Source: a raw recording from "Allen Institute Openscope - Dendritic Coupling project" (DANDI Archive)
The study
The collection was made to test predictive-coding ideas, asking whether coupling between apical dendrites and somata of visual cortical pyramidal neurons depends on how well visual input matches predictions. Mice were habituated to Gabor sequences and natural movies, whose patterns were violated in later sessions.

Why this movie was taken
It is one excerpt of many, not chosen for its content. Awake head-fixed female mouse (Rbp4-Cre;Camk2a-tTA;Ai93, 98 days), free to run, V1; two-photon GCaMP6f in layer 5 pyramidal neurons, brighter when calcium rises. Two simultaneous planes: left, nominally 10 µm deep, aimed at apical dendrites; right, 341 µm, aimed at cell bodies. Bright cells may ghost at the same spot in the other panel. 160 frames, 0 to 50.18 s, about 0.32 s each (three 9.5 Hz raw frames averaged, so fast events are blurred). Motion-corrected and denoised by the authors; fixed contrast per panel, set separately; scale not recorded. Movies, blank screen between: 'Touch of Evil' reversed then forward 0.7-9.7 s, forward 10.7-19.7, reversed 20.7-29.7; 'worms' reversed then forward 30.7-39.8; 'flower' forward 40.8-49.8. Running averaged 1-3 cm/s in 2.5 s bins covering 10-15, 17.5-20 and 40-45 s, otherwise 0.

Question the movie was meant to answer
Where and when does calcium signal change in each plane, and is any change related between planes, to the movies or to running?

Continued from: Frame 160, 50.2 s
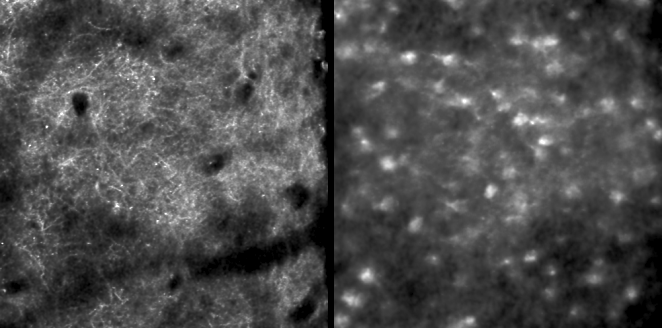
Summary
Layer 5 pyramidal neurons receive much of their local input near the soma and long-range feedback in the apical tuft. In other work, back-propagating spikes and dendritic calcium spikes couple the two ends, tuft events are mostly widespread within a cell, and about 40% of somatic events fail to reach the tuft [PMC6974354]. Here both planes show sparse, brief, staggered calcium rises. Separate somata fire from the first second, with strong bursts in a lower-left soma (18.0 s), two central somata (26.5-26.8 s), a lower-right soma (28.7 s), another central soma (38.5 s onward) and a corner soma (0.6, 9.8 and 48.3 s).

Several branches often flare as a set, at 11.7, 12.0, 17.7, 18.6-18.9, 24.6, 25.9, 28.1-28.7, 39.4-40.1, 42.0 and 45.1 s, while a few flash alone (14.8, 34.1 s). Most events fade within one to a few seconds, dendrites before somata, as extrusion and GCaMP6f unbinding would produce. By 50.2 s the starting pattern of bright somata has largely returned, so resting calcium or expression probably sets much of their brightness.

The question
Partly answered. The planes are related in repeated, selective pairings. The oblique and lower central branches fire with one deep element at 12.0, 18.6-18.9, 39.8 and 42.0 s (correlation 0.97, at most 0.30 after time shifts). A thin branch fires with the lower-right soma at 28.7 and 39.4 s, and left-hand branches with a left-central soma at 40.1 and 45.1-45.4 s. The 24.6 and 28.1 s pairings occur once here, but in a recording of the same field three days earlier the same combinations fired together. Many somatic bursts have no visible dendritic partner, which the thin superficial plane could explain. No visible trunk proves shared cells, and the averaged frames cannot order the planes.

No movie or reversal onset evokes a population volley, and single presentations cannot establish scene tuning. Running is not required: strong events occur at 24.6, 28.1 and 48.3 s with none recorded. More dendritic area is active in running bins (0.55% against 0.16%), but with three bouts that is not clearly beyond chance (p about 0.08 by time shifts). In other work running raises activity without changing coupling [PMC6974354].

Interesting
1. The deep element that pairs with the oblique branches is narrow but recovers slightly later than they do. It may be an obliquely cut apical trunk or a slender soma of the same neuron. Confidence is high for the pairing, moderate for a shared cell and low for its identity. Tracing through a z-stack would check this.

2. The central pair with the upper central arbor, and the far-right soma with the branches around the central and right-hand vessels, fire together on two days, suggesting that these are single neurons sampled at both ends. Confidence is moderate, because shared input could persist across days. Stimulating one soma while imaging the tuft would test it.

3. Nearby somata sometimes burst almost together (17.0, 26.5 s), which could reflect shared local input. Confidence is low, since chance and neuropil contamination could contribute. Neuropil-corrected pairwise correlations by distance, across repeated clips and blank periods, would help separate these possibilities.

